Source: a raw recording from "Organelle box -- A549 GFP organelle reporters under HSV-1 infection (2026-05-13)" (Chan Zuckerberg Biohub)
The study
Live A549 human lung adenocarcinoma cells, each well carrying one GFP-tagged organelle marker, were left uninfected or given mCherry-tagged herpes simplex virus 1 (HSV-1) at MOI 3 and imaged on a spinning-disk confocal.

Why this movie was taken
It is one of 15 fields from infected well C3 with the COG8 marker; 9 fields of well D3 are the uninfected control. The collection records organelles, cell shape, virus signal and nuclei together over time; this field was not chosen for what it shows. Four panels of one field: top left, GFP-tagged COG8 (Golgi marker), maximum projection that may not span the whole cell depth; top right, label-free phase, one plane; bottom left, the virus's mCherry, which fills infected cells, one plane; bottom right, Hoechst (DNA), one plane. 0.352 µm per pixel. Eight frames, at 0, 3, 6, 9, 12, 15, 18 and 21 h after virus was added. Cells can move, divide or detach unseen between frames. Contrast is fixed, fluorescence has gamma 0.7 and bright parts can saturate; bleaching, drift and focus are uncorrected.

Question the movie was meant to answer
Do the COG8-GFP signal, cell shape, virus mCherry and nuclei change over 21 h after virus is added, and if so when and in which cells?

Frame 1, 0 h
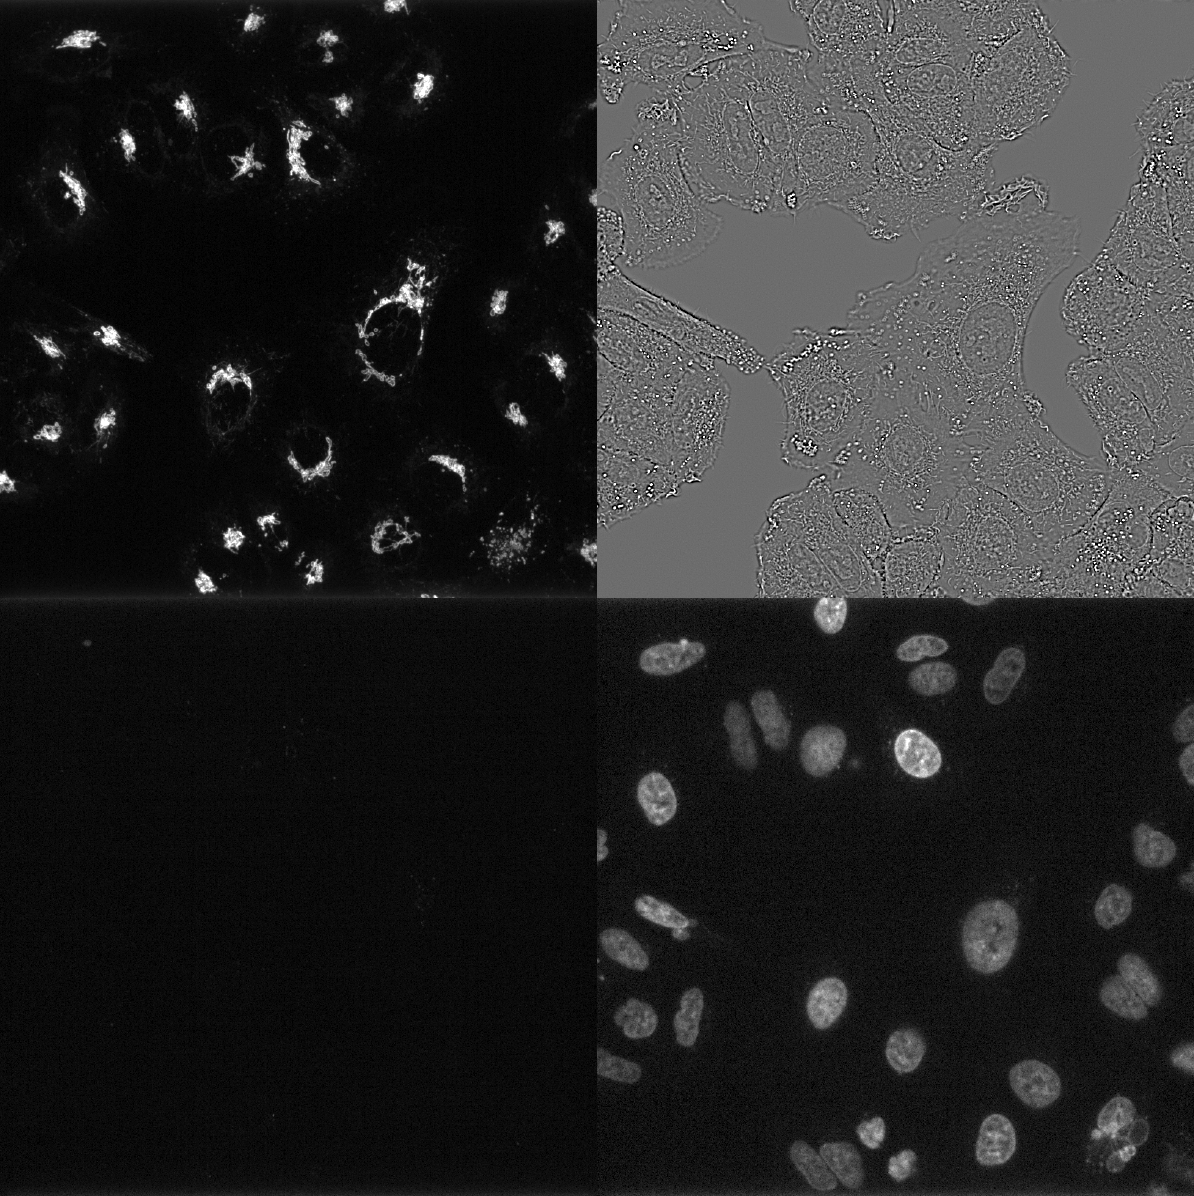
These A549 epithelial cells carry GFP on COG8, a subunit of the COG complex, which tethers vesicles recycling between Golgi cisternae and so keeps glycosylation enzymes in place. Microtubules and dynein normally gather Golgi stacks into a ribbon beside the nucleus, and most cells here have that layout: a compact COG8 cluster or a crescent hugging one side of the nucleus. The giant cell at mid-field, with its oversized nucleus, strings its Golgi around much of the nuclear rim.

Not every cell starts out typical. Two small, bright neighbouring nuclei, with compact COG8 on their far sides and loose fragments nearby, are probably recent daughters rebuilding their Golgi after mitosis. Near the lower right, a cell with a lobed, fragmented nucleus already has scattered COG8 puncta, so dispersal alone cannot be read as infection.

HSV-1 delivers its genome to the nucleus, and in other work it acquires its final envelope at trans-Golgi and endosomal membranes and disperses the Golgi late. The experiment asks whether that happens here, and in which cells. So far no cell is filled with mCherry; the faint perinuclear specks are probably autofluorescence or bleed-through. Cells lie flat in islands with spread lamellae, and most nuclei are smooth ovals, so this is effectively a pre-expression baseline.

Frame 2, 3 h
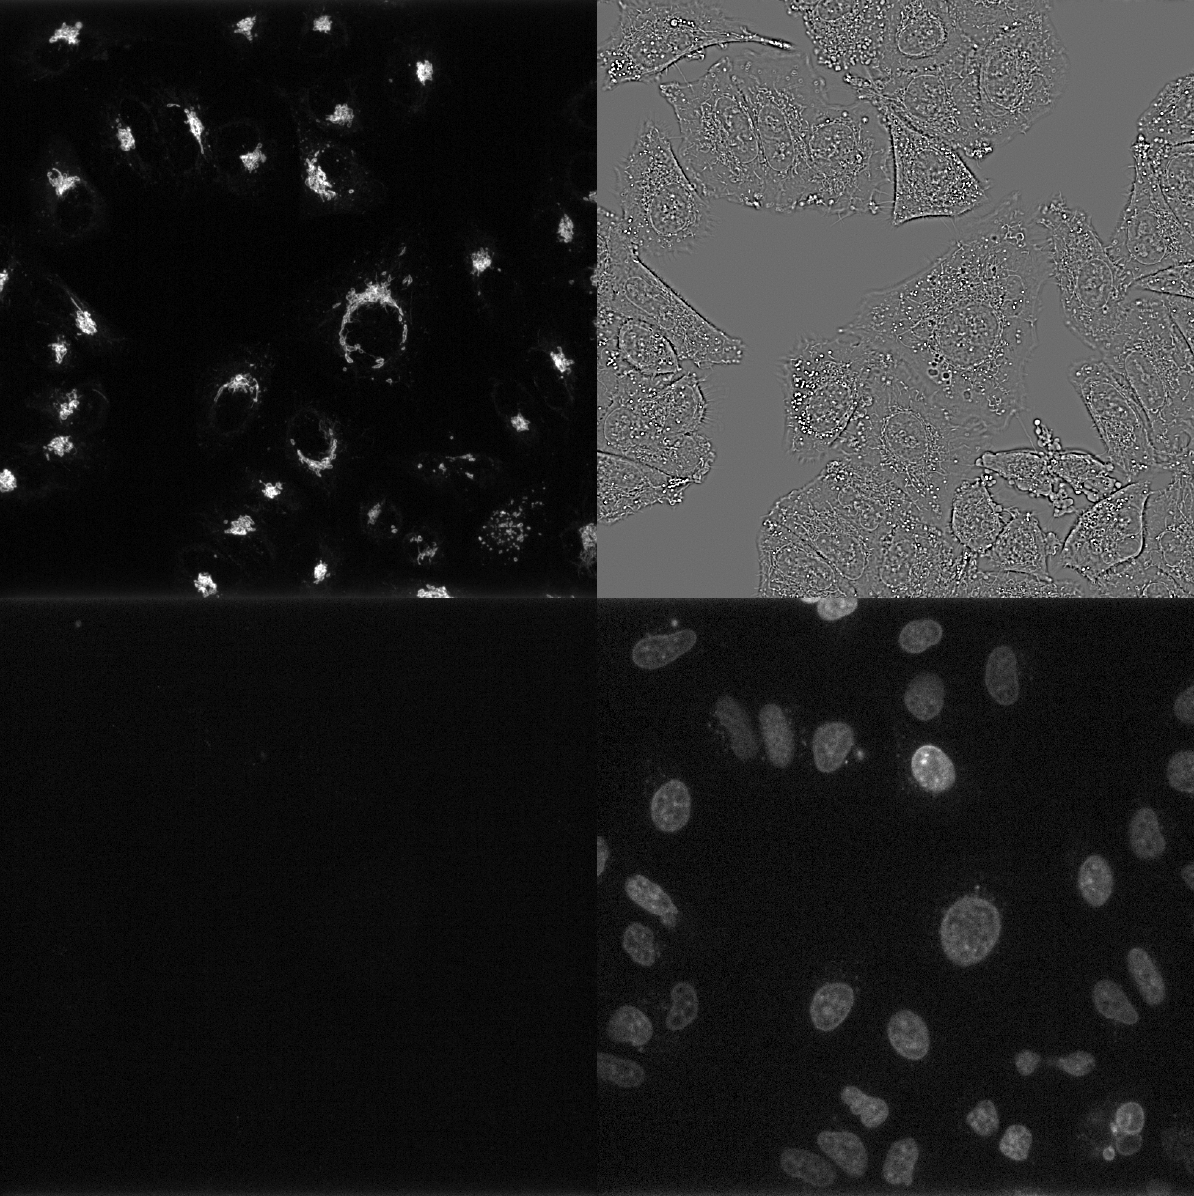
The cells are still cycling and rearranging their Golgi, and no change can yet be pinned on the virus. No cell is filled with mCherry at 3 h. That doesn't prove the cells are uninfected, since viral entry and the first viral transcripts can precede detectable reporter. One cell above the giant has drawn in to a sharply outlined triangle, and cells cover slightly less of the field than at 0 h (about 76% against 80%), whereas uninfected fields spread over the same 3 h.

Two cells near the lower right have probably divided: each large oval nucleus is replaced by a pair of small ones. In one pair, two small, adjoining cells carry dim, broken COG8, as expected while mitotic Golgi fragments reassemble. In the other, the nuclei remain joined by a faint Hoechst tail, perhaps a chromatin bridge, inside an elongated, blebbing cell whose former COG8 crescent is now a string of fragments; an abnormal division or early death is also possible.

The suspected daughters from 0 h now have compact COG8 and larger nuclei, supporting post-mitotic rebuilding. The giant cell keeps its perinuclear Golgi but shows more round, vacuole-like bodies. Hoechst dims by about 40%, more than in uninfected fields on the same schedule (0–22%), so bleaching alone is an unlikely cause; focus or dye loss may add to it, and I wouldn't read it as chromatin loss.

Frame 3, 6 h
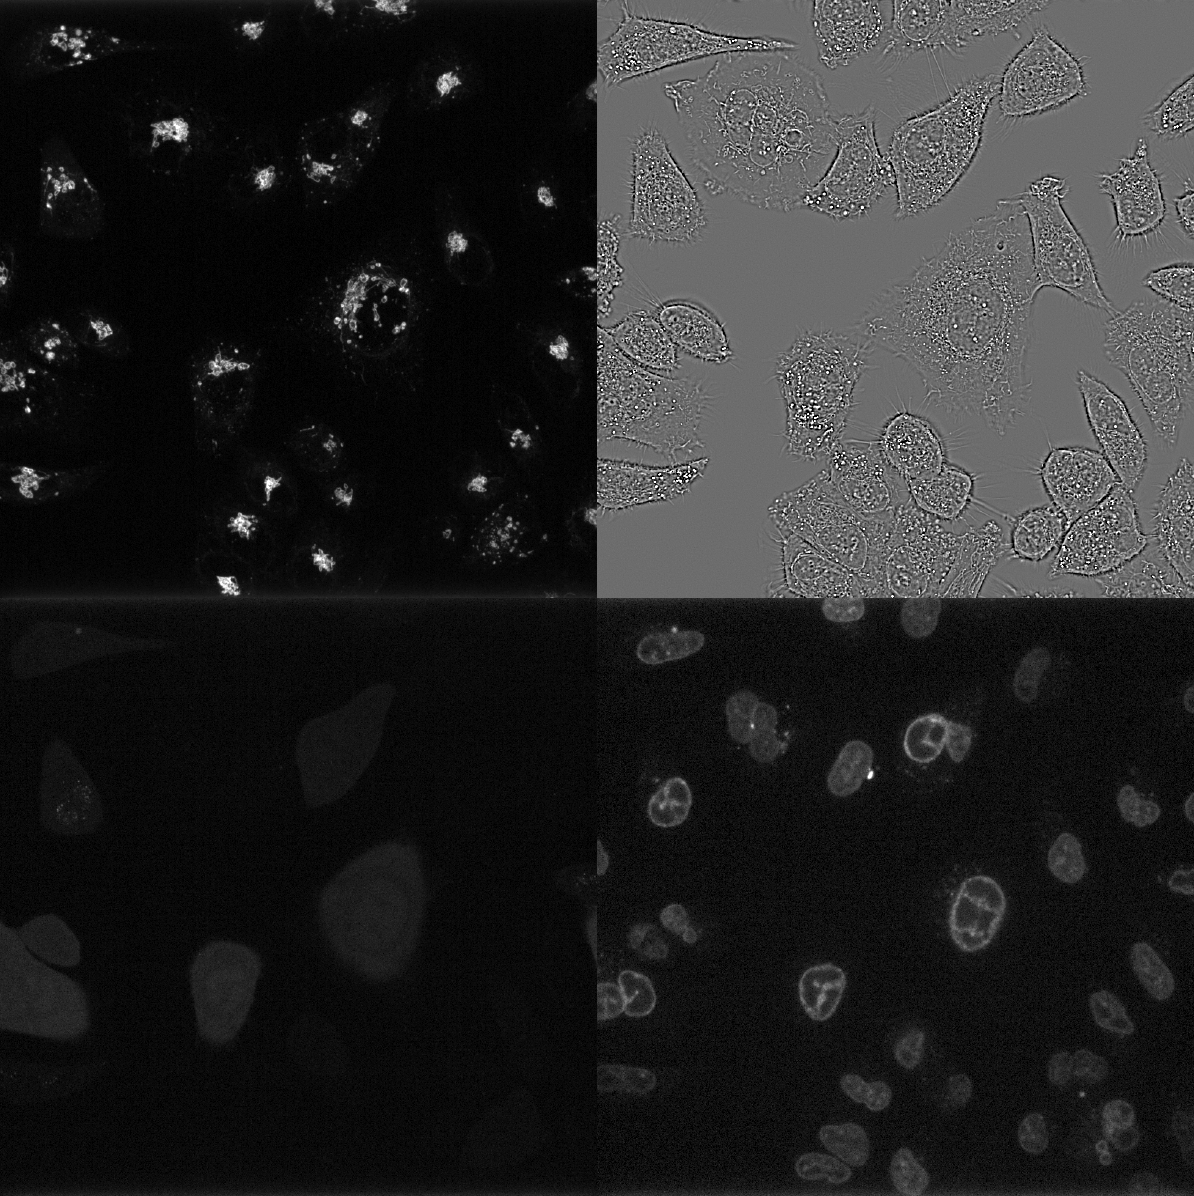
Viral expression is now under way in a subset of cells, with their nuclei and Golgi changing in the same 3 h interval. Faint mCherry fills the giant cell, the cell just below it, a left-edge group and several others. In many of them host DNA has moved to the nuclear rim and thin septa around Hoechst-poor areas, probably viral replication compartments displacing chromatin. The tapered left-edge cell already carries fine mCherry specks over its nucleus.

The giant cell's COG8 ribbon has broken into swollen, ring-like pieces, some overlying the nucleus in projection. The neighbour below it has lost its crescent to a cap plus scattered puncta, while many cells without clear mCherry keep compact Golgi. The rings may be dilated or curled cisternae; 3 h sampling cannot say whether Golgi or chromatin changed first.

Some neighbours may have fused. Above the giant, two nuclei that lay in separately outlined cells at 3 h, each with its own COG8 cluster, now share one outline and one even mCherry fill, though only one has clear chromatin gaps. Another adjacent pair has become one broad, mCherry-negative cell with a single COG8 mass. Overlap is not excluded. The bridged cell has rounded around two adjoining nuclei with one compact Golgi, so failed cytokinesis now looks likelier than death.

Many cells have narrowed, leaving retraction fibres, including some without clear mCherry. Cells cover about 68% of the field, while uninfected fields have spread past 90%, so weakened adhesion probably precedes detectable reporter.

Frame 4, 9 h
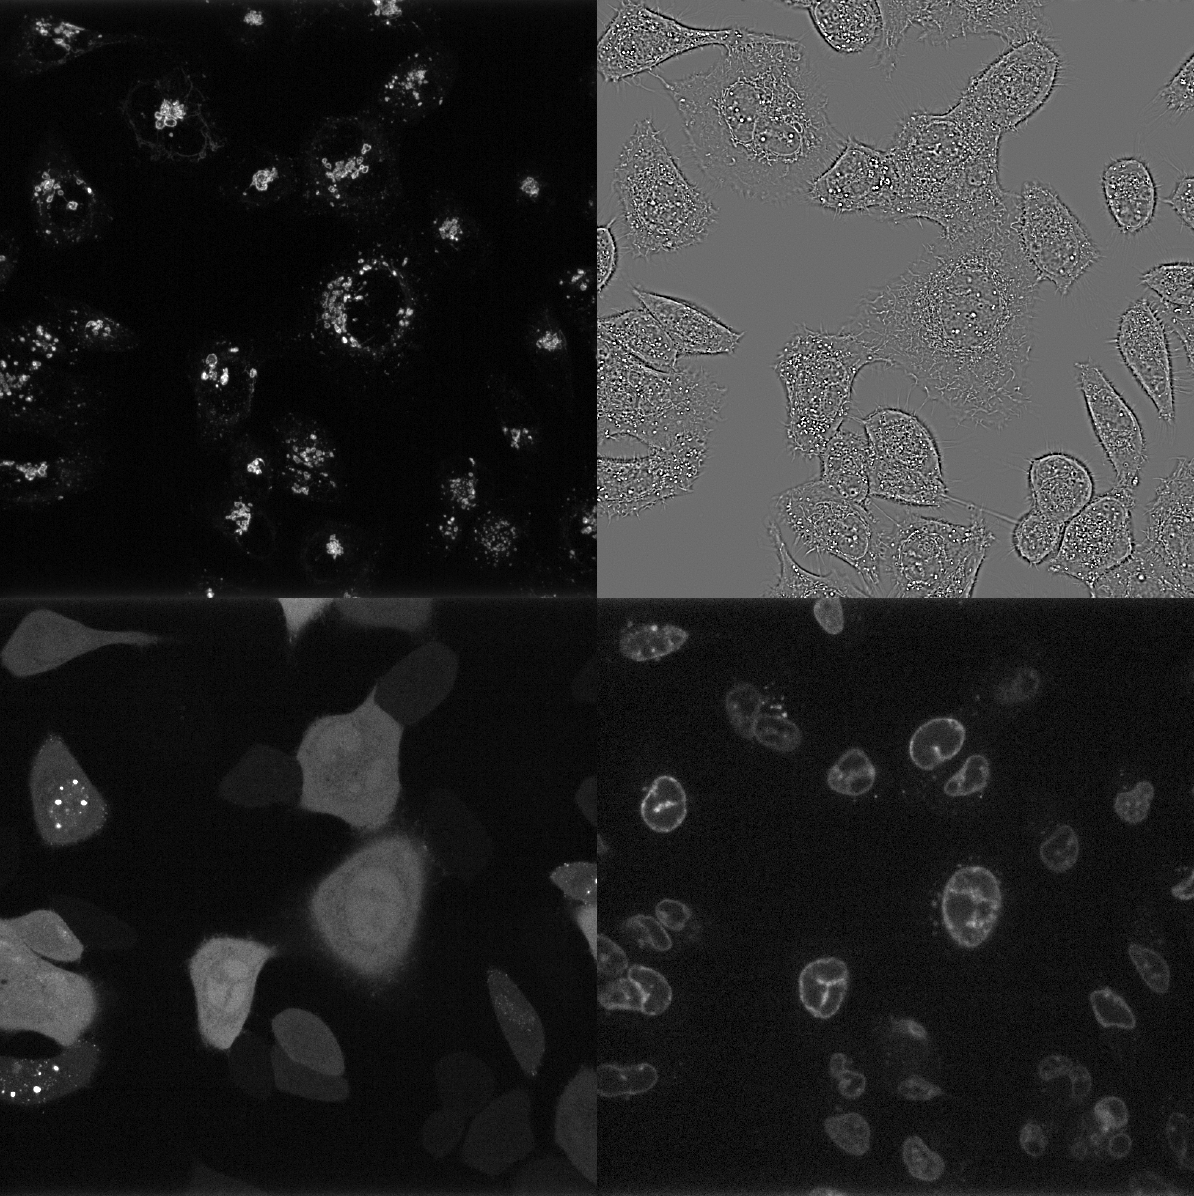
Infection is both deepening and spreading to more cells. mCherry has risen roughly six- to ninefold in cells that were faint at 6 h, and many others now fill dimly, so expression is staggered. In the cell below the giant and the two-nucleus cell above it, nuclear mCherry now forms lobes that occupy the Hoechst-poor areas and spare the DNA bands. This strengthens the replication-compartment reading, though free mCherry could simply fill space that chromatin has left. In the tapered left-edge cell the fine nuclear specks have become a few large bright puncta, perhaps viral protein aggregates or assembly sites; the tag is unspecified.

The giant cell's Golgi is now a ring of separate swollen bodies. The cell at the upper end of the central island has lost its compact COG8 to scattered pieces at barely detectable mCherry, the spread of its Golgi doubling from about 3 to 6 µm. A dim cell beside the two-nucleus cell has instead gained Hoechst-poor nuclear gaps while its Golgi remains clustered, so nuclear remodelling can precede dispersal and reporter level is a poor guide to it.

In the two-nucleus cell mCherry is equal around both nuclei, and the lagging nucleus now has gaps too, which supports a shared cytoplasm. Sharp mCherry steps elsewhere argue that most touching cells have not fused. The broad merged cell shows two nuclei and no clear mCherry, so if it did fuse, that preceded detectable reporter. Several cells have re-spread, but overall cover is no greater than at 6 h.

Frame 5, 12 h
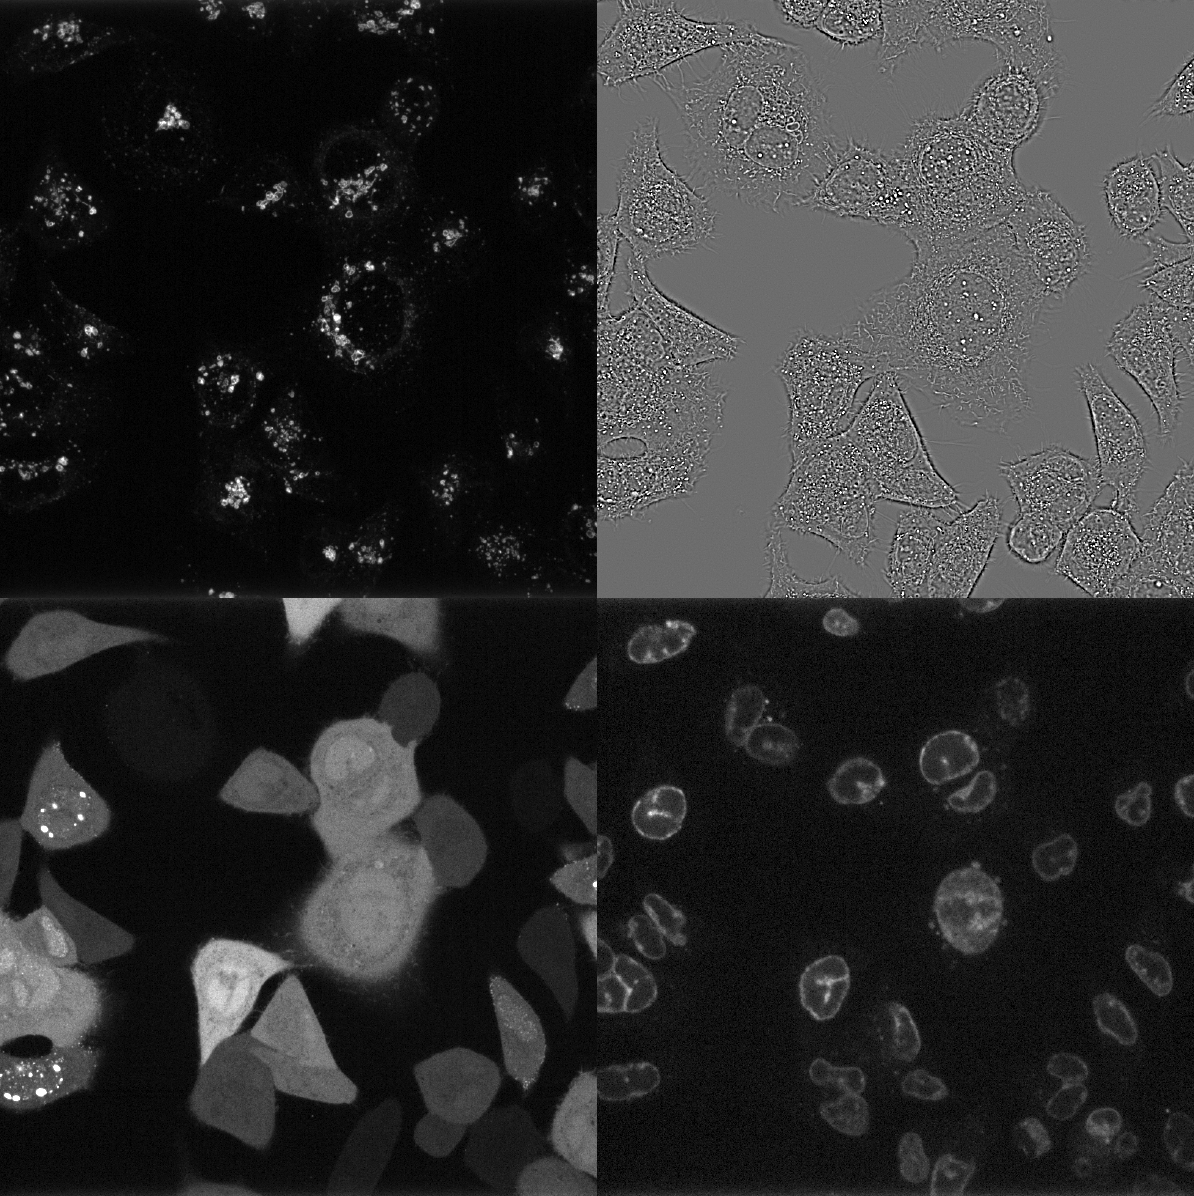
Infection is becoming nearly field-wide. mCherry rises in most cells that were dim at 9 h, and the broad binucleate cell now fills faintly around both nuclei, so it was probably pre-expression rather than uninfected. In the small cell beside the bright two-nucleus cell, mCherry has risen about tenfold and is now concentrated in the Hoechst-poor parts of its nucleus. In cells that lit up earlier, the nuclear lobes persist but the nucleus stays only about 1.2 to 1.3 times brighter than the cytoplasm, as at 9 h, so product is building up in both compartments together.

Golgi breakdown remains staggered. The cell at the upper end of the central island has rounded, and its COG8, in pieces since 9 h, is now well-separated puncta at only modest mCherry. By contrast, the small cell has brightened more yet keeps much of its COG8 clustered, so reporter level alone does not predict dispersal.

The giant cell's nucleus has widened by roughly a quarter since 9 h, and its Hoechst looks more diffuse. Expanding replication compartments could explain the growth; focus may contribute to the blur. Its first mCherry spots appear near the Golgi ring.

Bright mCherry puncta have enlarged or multiplied in the lower-left cell. Several cells below the giant have spread again, so most infected cells still adhere.

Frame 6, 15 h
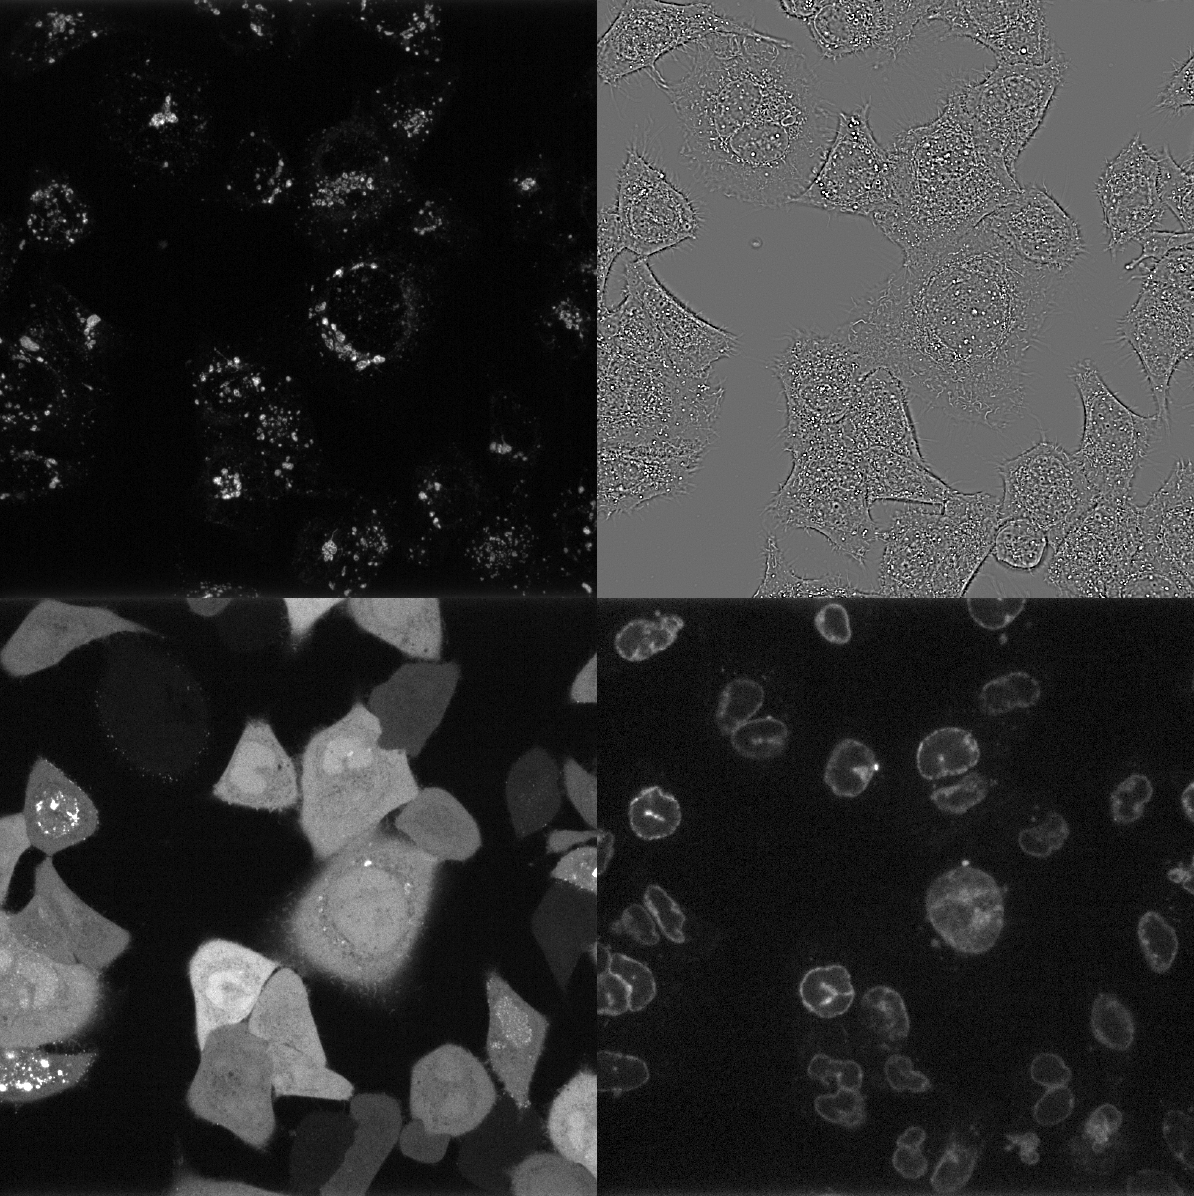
Viral product is still building up, and Golgi breakdown now reaches cells whose nuclei were remodelled earlier. In the small cell beside the bright two-nucleus cell, mCherry has about doubled, and its nuclear lobes, already faintly visible at 12 h, stand out sharply, notched where Hoechst-dense chromatin remains. Its compact COG8 has meanwhile become an arc of pieces around the nucleus. Chromatin gaps appeared there at 9 h, so in this cell nuclear change came well before dispersal.

In the tapered left-edge cell, the few round nuclear mCherry bodies have become many irregular ones, while its swollen COG8 pieces have given way to smaller puncta encircling the nucleus. The giant cell's mCherry spots near its Golgi ring brighten and multiply, perhaps viral protein at assembly membranes or in lysosomes, and its nucleus has widened further.

The binucleate cell stays faint and keeps a COG8 core, so it still lags, but mCherry specks now line its margin. The rounded upper cell has re-spread with its Golgi still in pieces, though regrouped nearer one side of the nucleus. That rounding was therefore not death, and fragmentation does not require a rounded shape.

